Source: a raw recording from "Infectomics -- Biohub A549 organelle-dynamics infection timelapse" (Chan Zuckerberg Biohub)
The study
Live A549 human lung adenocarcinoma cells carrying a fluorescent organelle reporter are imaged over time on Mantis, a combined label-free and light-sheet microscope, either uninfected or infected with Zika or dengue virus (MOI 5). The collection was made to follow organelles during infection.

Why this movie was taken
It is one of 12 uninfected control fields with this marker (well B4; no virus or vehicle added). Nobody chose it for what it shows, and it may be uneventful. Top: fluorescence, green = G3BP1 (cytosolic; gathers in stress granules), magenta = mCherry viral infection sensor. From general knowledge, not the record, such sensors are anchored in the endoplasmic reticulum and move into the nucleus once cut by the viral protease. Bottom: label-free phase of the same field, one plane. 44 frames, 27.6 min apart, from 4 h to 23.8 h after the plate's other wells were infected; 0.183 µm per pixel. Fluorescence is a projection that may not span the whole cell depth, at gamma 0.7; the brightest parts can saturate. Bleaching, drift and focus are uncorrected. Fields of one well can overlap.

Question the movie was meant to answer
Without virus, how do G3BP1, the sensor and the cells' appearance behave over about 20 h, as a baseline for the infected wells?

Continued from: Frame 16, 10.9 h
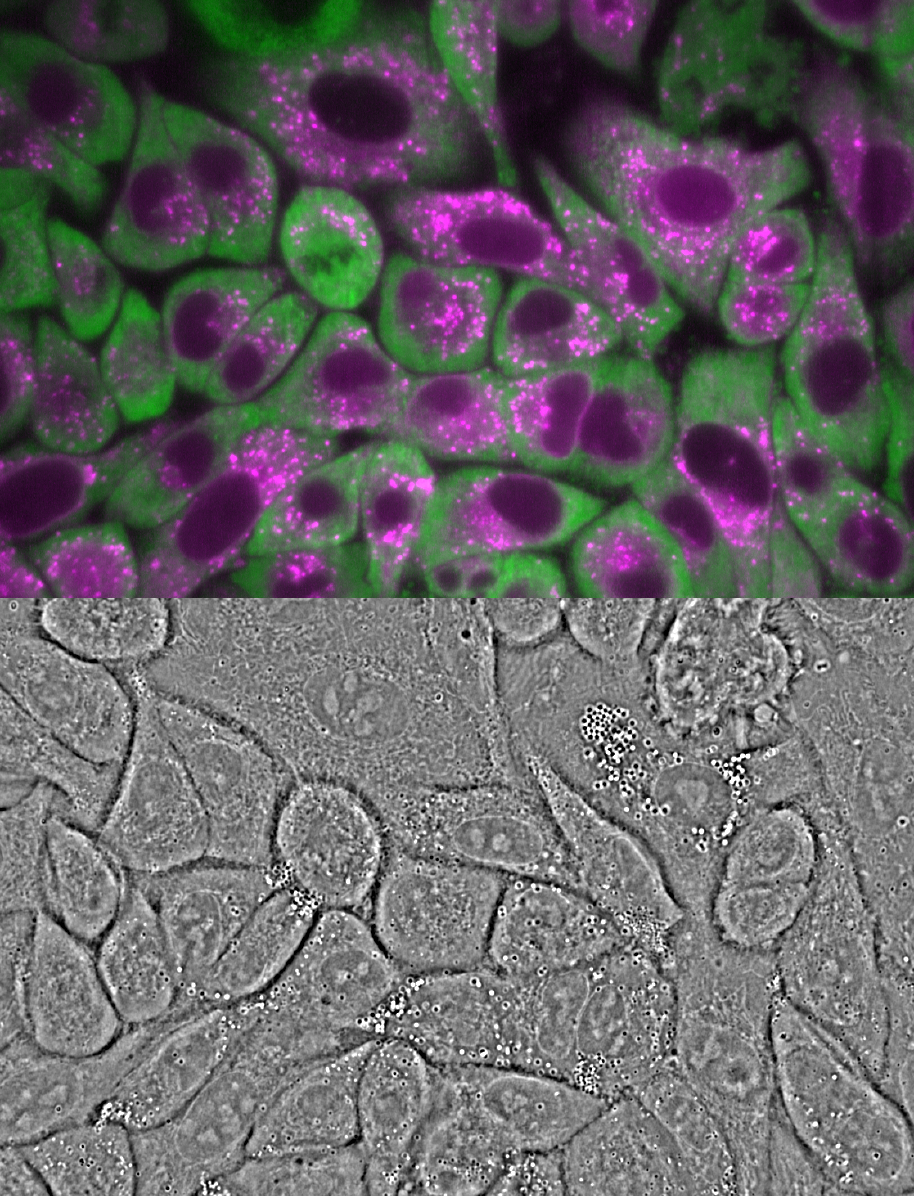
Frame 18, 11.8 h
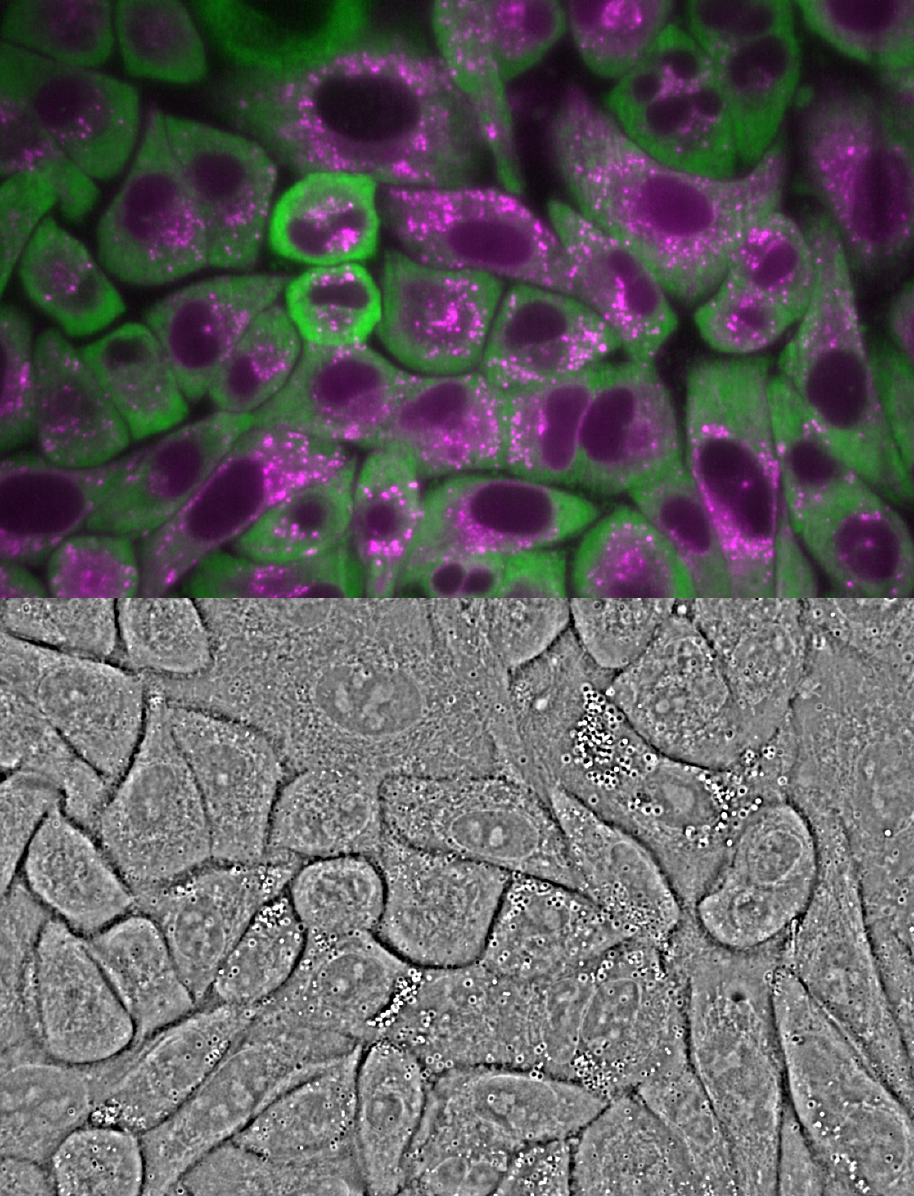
The cell richest in G3BP1 completes division, confirming metaphase at 10.9 h. By 11.4 h it is two round cells, each with a bar-like area excluding G3BP1, probably a compact chromosome mass with its envelope re-forming. These areas are larger by 11.8 h, as expected if chromatin decondenses and nuclear import resumes. G3BP1 brightens again around them as it is confined to the cytoplasm, perhaps also as the daughters settle into the imaged depth, and still forms no granules. Sensor bodies are inherited by both.

The blebbed cell at the top edge survives an abnormal division: by 11.4 h at least two, perhaps three or four, smooth bodies occupy its place. By 11.8 h one contains four separate nuclear areas around a sensor cluster, and its neighbour a single crescent-shaped one. Multipolar or failed segregation in a polyploid parent would explain this, given its earlier lobed or double nucleus. In other cells, tetraploid parents do enter multipolar mitosis (PMC3208627). Such fragmented nuclei therefore arise here without virus.

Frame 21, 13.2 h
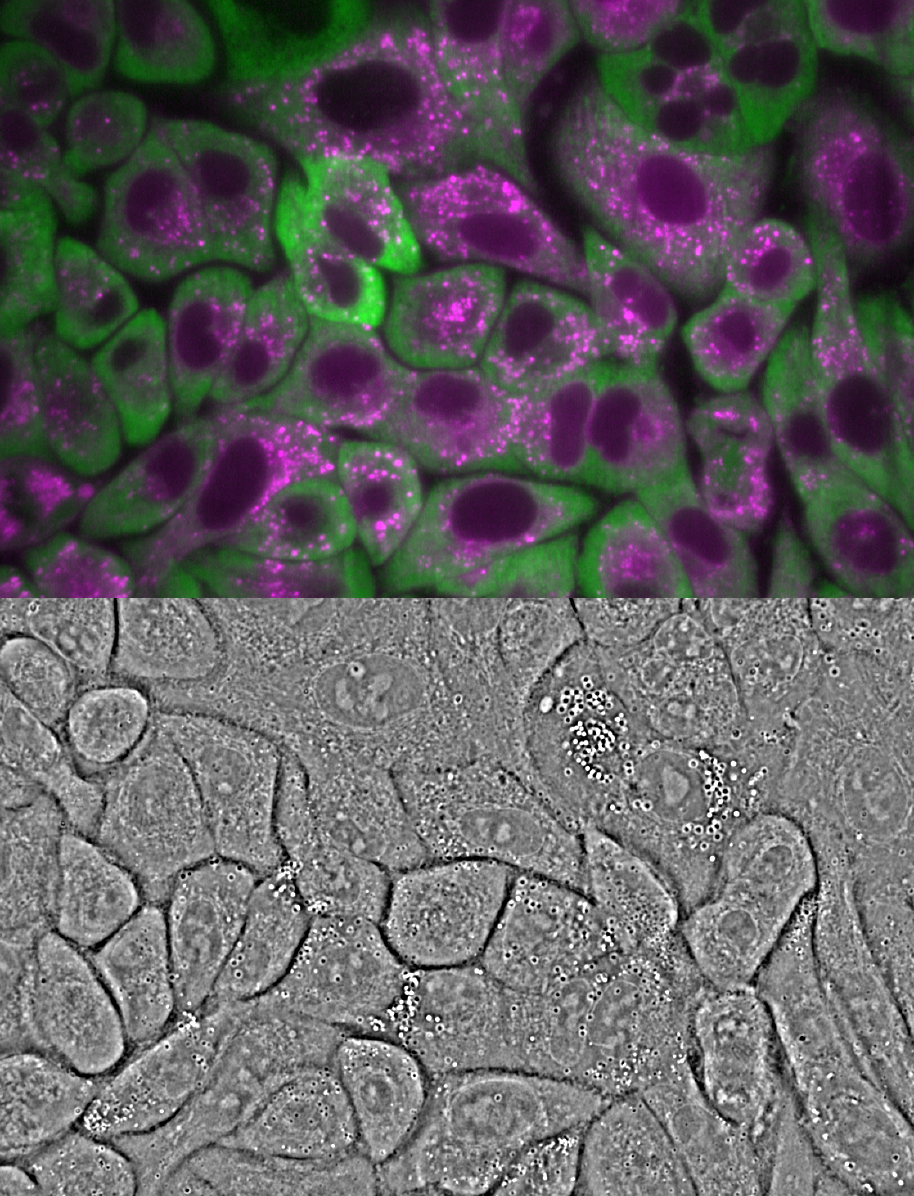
Division continues in this uninfected sheet. Near its upper left edge, one cell still single at 12.3 h is two lobed, blebbing bodies at 12.7 h and two round cells at 13.2 h.

An elongated cell beside the recently divided pair reaches anaphase within an hour. Its large nucleus has a smooth outline with a small sensor-bearing cleft at 12.3 h, but at 12.7 h sensor-bearing material cuts deeply into it, perhaps as microtubules and dynein indent the envelope before breakdown. By 13.2 h the cell has narrowed and two thin bands that exclude G3BP1 face each other about 13 µm apart, one near each end. These are probably the separating chromosome sets, with G3BP1 filling the space between them and sensor bodies beyond each band and along one side. Lobed nuclei crossed by sensor therefore need not mean infection. A cell at the lower left edge also rounds up and loses its clear nucleus, probably for the same reason.

The G3BP1-rich daughters spread again as their nuclei enlarge, still without stress granules. The product of disturbed mitosis keeps its four nuclear areas, now larger, around a sensor cluster, supporting lasting multinucleation rather than prompt death.

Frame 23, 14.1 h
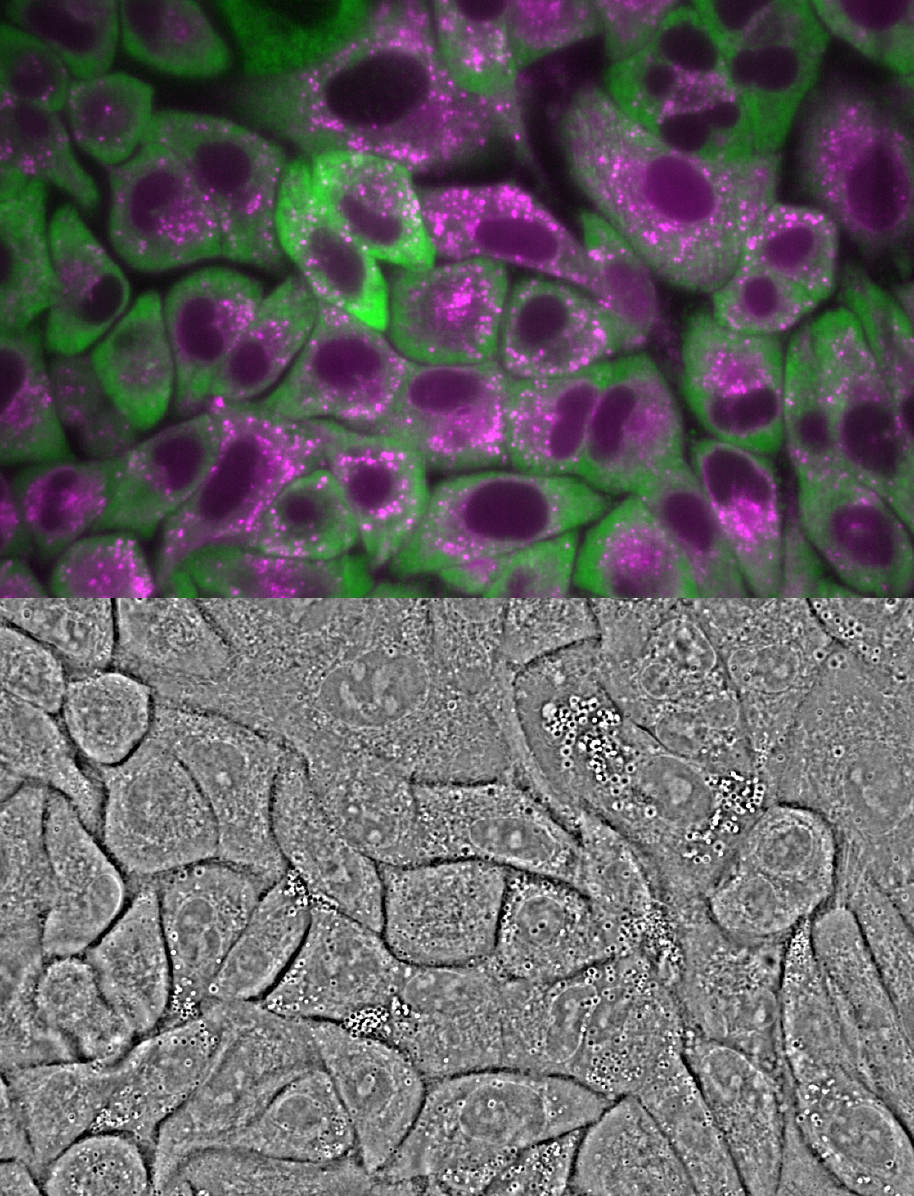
The elongated cell finishes dividing. By 13.7 h it is two cells whose compact nuclear areas exclude G3BP1. Each daughter's sensor bodies cluster on the side of its nucleus away from its sister, probably gathered at the former spindle poles along centrosomal microtubules, perhaps by dynein. By 14.1 h both daughters have spread around rounder nuclei, again consistent with chromatin decondensation and nuclear import.

The rounded cell at the lower left edge also seems to have finished mitosis. A narrow bar without G3BP1 crosses it at 13.7 h, flanked by sensor bodies, and is broader by 14.1 h as the cell flattens; a sister, if present, would lie beyond the edge of the field. Above it, an oval cell rounds and then becomes rough and dim with no clear nucleus; cytokinetic blebbing is likely, injury possible.

The G3BP1-rich daughters keep spreading without granules, and the multinucleated cell persists with its separate nuclear areas, consistent with survival.

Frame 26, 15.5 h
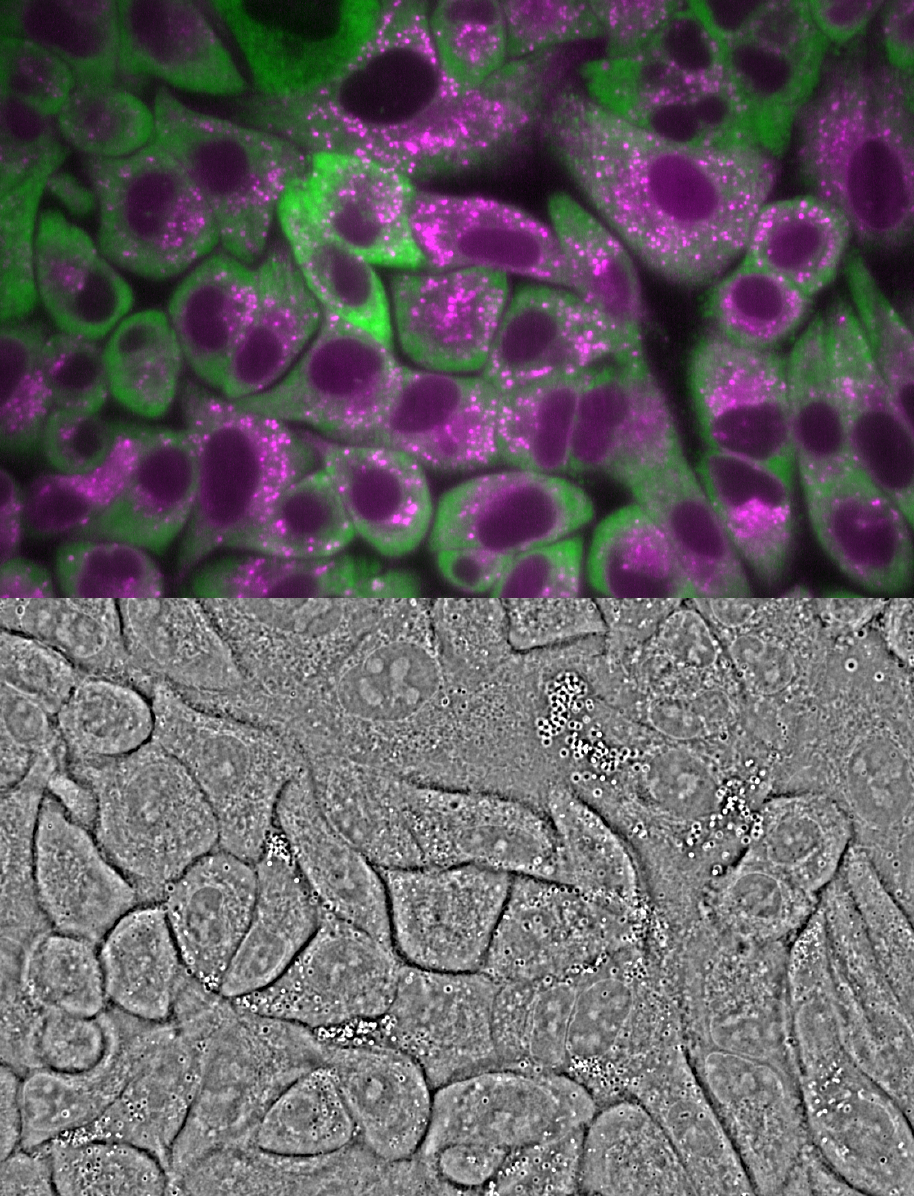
The rough, dim cell near the lower left edge was in late division rather than injured. By 14.6 h two bodies occupy its place, and by 15.5 h they are two smooth, rounded cells, each with a nuclear area that excludes G3BP1. This is consistent with re-formed envelopes and renewed import. Blebbing and dim reporters in one frame are therefore poor evidence of death here.

The two daughters of the elongated cell keep their mirror-image layout: their nuclei face each other across the shared border, and the sensor bodies stay clustered on the far sides. The clusters have lasted at least 1.8 h since the daughters separated, probably because dynein still holds the bodies near the centrosomes.

The G3BP1-rich daughters stay spread, with no convincing stress granules, and the multinucleated cell survives with its separate nuclei. The sheet also loosens, as a gap lengthens beside the large granule-rich cell, probably through neighbours retracting or migrating. No general shift of sensor into nuclei appears.

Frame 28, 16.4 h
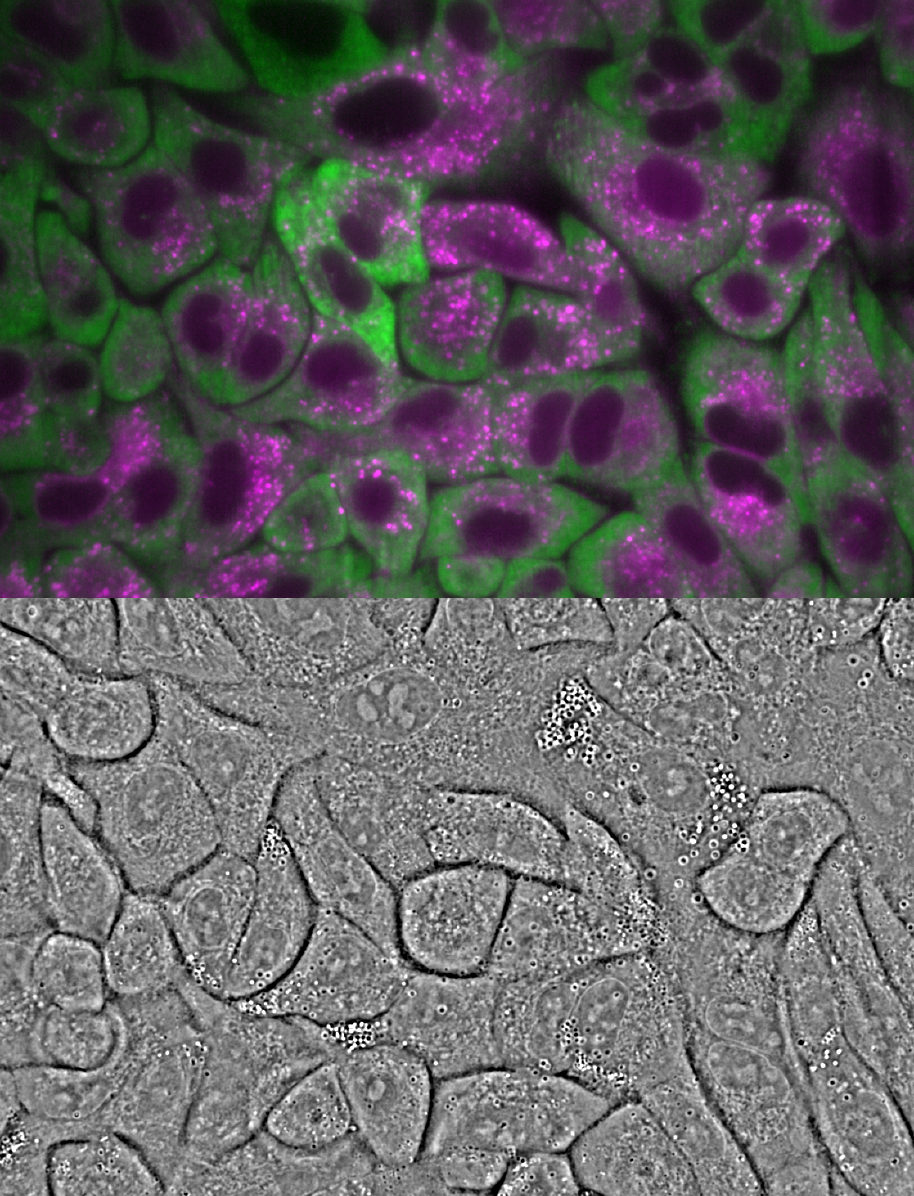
No new division completes in this interval, while the youngest cells settle into the sheet. The pair beside the large granule-rich cell changes from two rounded bodies to one smooth, bent outline around two nuclei. Close adhesion probably explains this, though a failed cytokinesis cannot be excluded. The mirror-image daughters spread and their sensor clusters loosen, still on the far sides of the nuclei, as if the hold near the centrosomes is relaxing.

One polygonal cell with central sensor bodies rounds progressively. Those bodies obscure its nucleus, so mitotic entry is possible but unproven. A small triangular cell loses its clear nuclear area without rounding, more likely because the fluorescence samples a different depth than because its envelope broke down.

The large cell's refractile granules gather into tighter clusters, consistent with transport or cytoplasmic contraction. Because one cluster lies where fluorescence is dim, part of the gap I described may be thin cytoplasm. G3BP1 stays diffuse, and the multinucleated cell persists.

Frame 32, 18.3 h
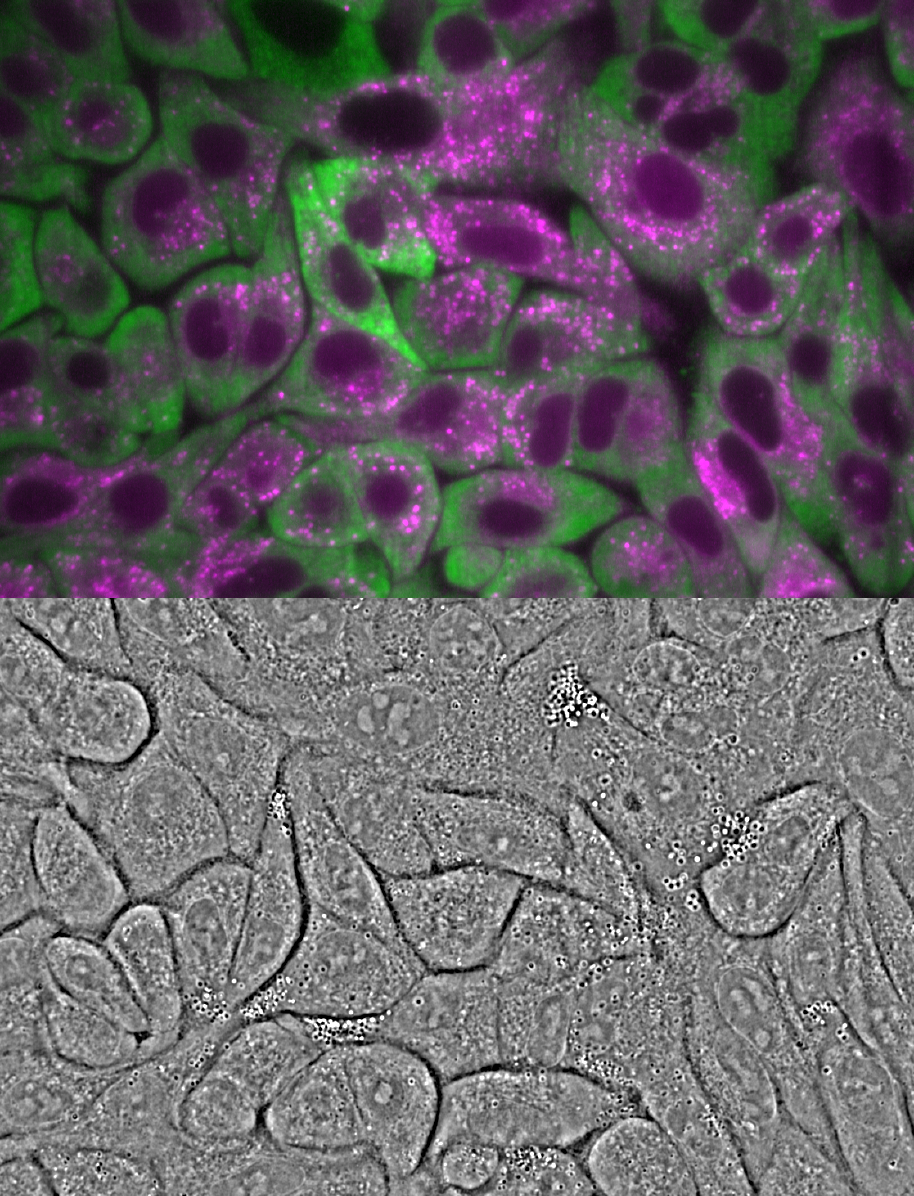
One more division occurs in the lower-left part of the sheet. At 16.4 h the cell is spread around a large oval nucleus; by 16.9 h its nuclear boundary is obscured. At 17.4 h two compact, rounded bodies are visible in phase, with coarse sensor clumps. By 18.3 h two daughters lie side by side and nuclear areas excluding G3BP1 are returning, consistent with re-formed envelopes and import. Near the lower edge another cell, spread around a nucleus at 17.8 h, has rounded by 18.3 h and lost its nuclear outline, probably as it enters mitosis.

The polygonal cell I suspected of entering mitosis instead flattens without dividing, so its rounding was more likely a temporary change in adhesion or contractility.

The mirror-image daughters elongate and their shared border turns steeper, carrying the nuclei with it, while sensor bodies now stretch along the nuclei's outer sides. Shape change and crowding probably reorient the joined pair. Beside the large granule-rich cell, the bent pair shows a clearer division between its two bodies, favouring adhesion over failed cytokinesis.

G3BP1 forms no convincing stress granules, the sensor shows no general nuclear shift, and the multinucleated cell persists.

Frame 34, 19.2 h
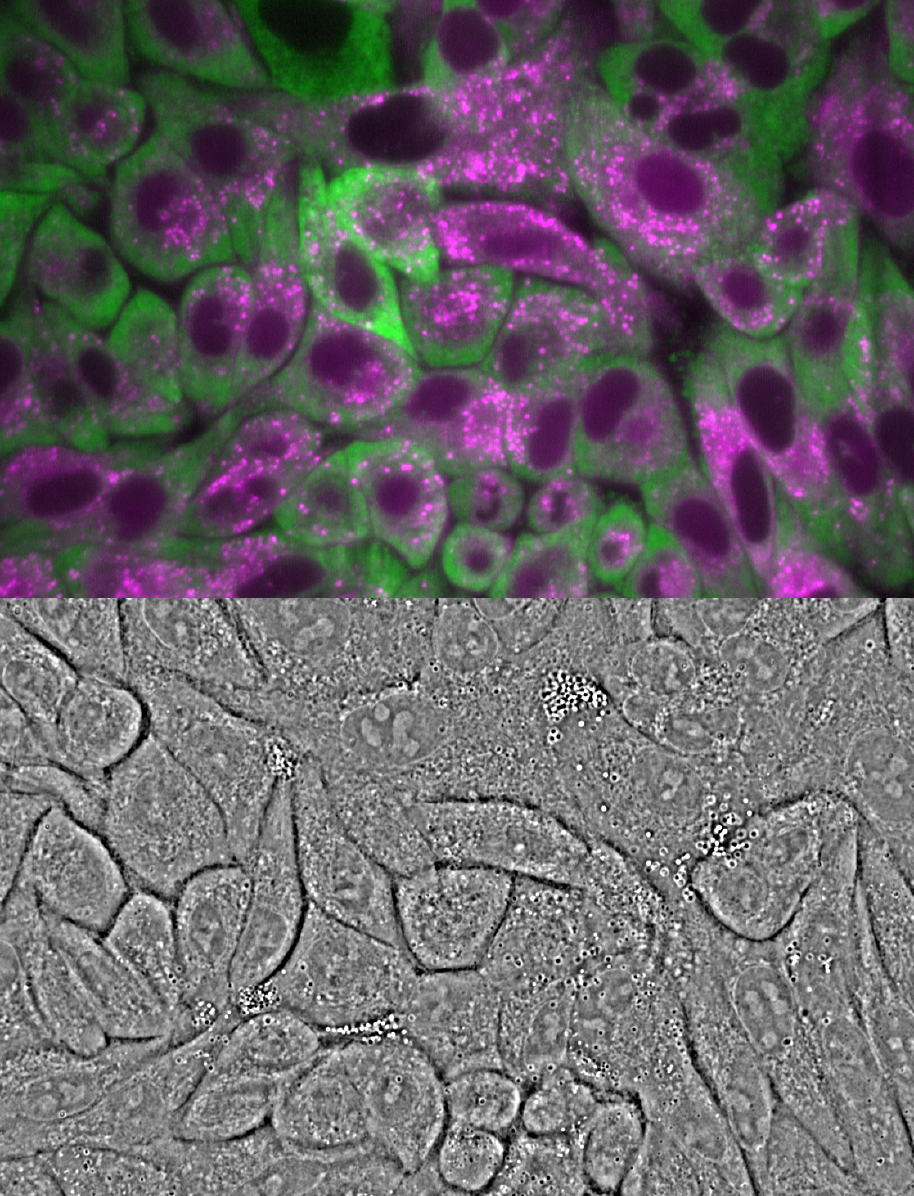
Two neighbouring cells near the lower edge divide at almost the same time. The lens-shaped one goes from interphase to two daughters in under an hour. At 18.3 h it is spread around a nucleus that excludes G3BP1. By 18.7 h it has pulled in its tips, lost its nuclear boundary and mixed both reporters around a small irregular centre, probably condensed chromosomes. By 19.2 h two round cells of similar size each hold a small, curved area without G3BP1, probably compact chromatin with its envelope re-forming. Sensor bodies sit beside it in both.

The cell to its right, already round at 18.3 h, is slightly ahead. At 18.7 h it is two bodies: a rough, blebbed, dim one and a rounded one with a compact dark mass among its sensor bodies, as expected in cytokinesis. By 19.2 h both are smooth, each with a nuclear area beside a sensor cluster. A small G3BP1-rich round cell also shows a central nuclear area; it has been small, and intermittently showed one, for hours, so changing sampled depth explains this better than mitosis.

One G3BP1-rich daughter rounds slightly and its nucleus blurs beneath sensor bodies; mitotic entry is possible but unproven. No convincing stress granules form.

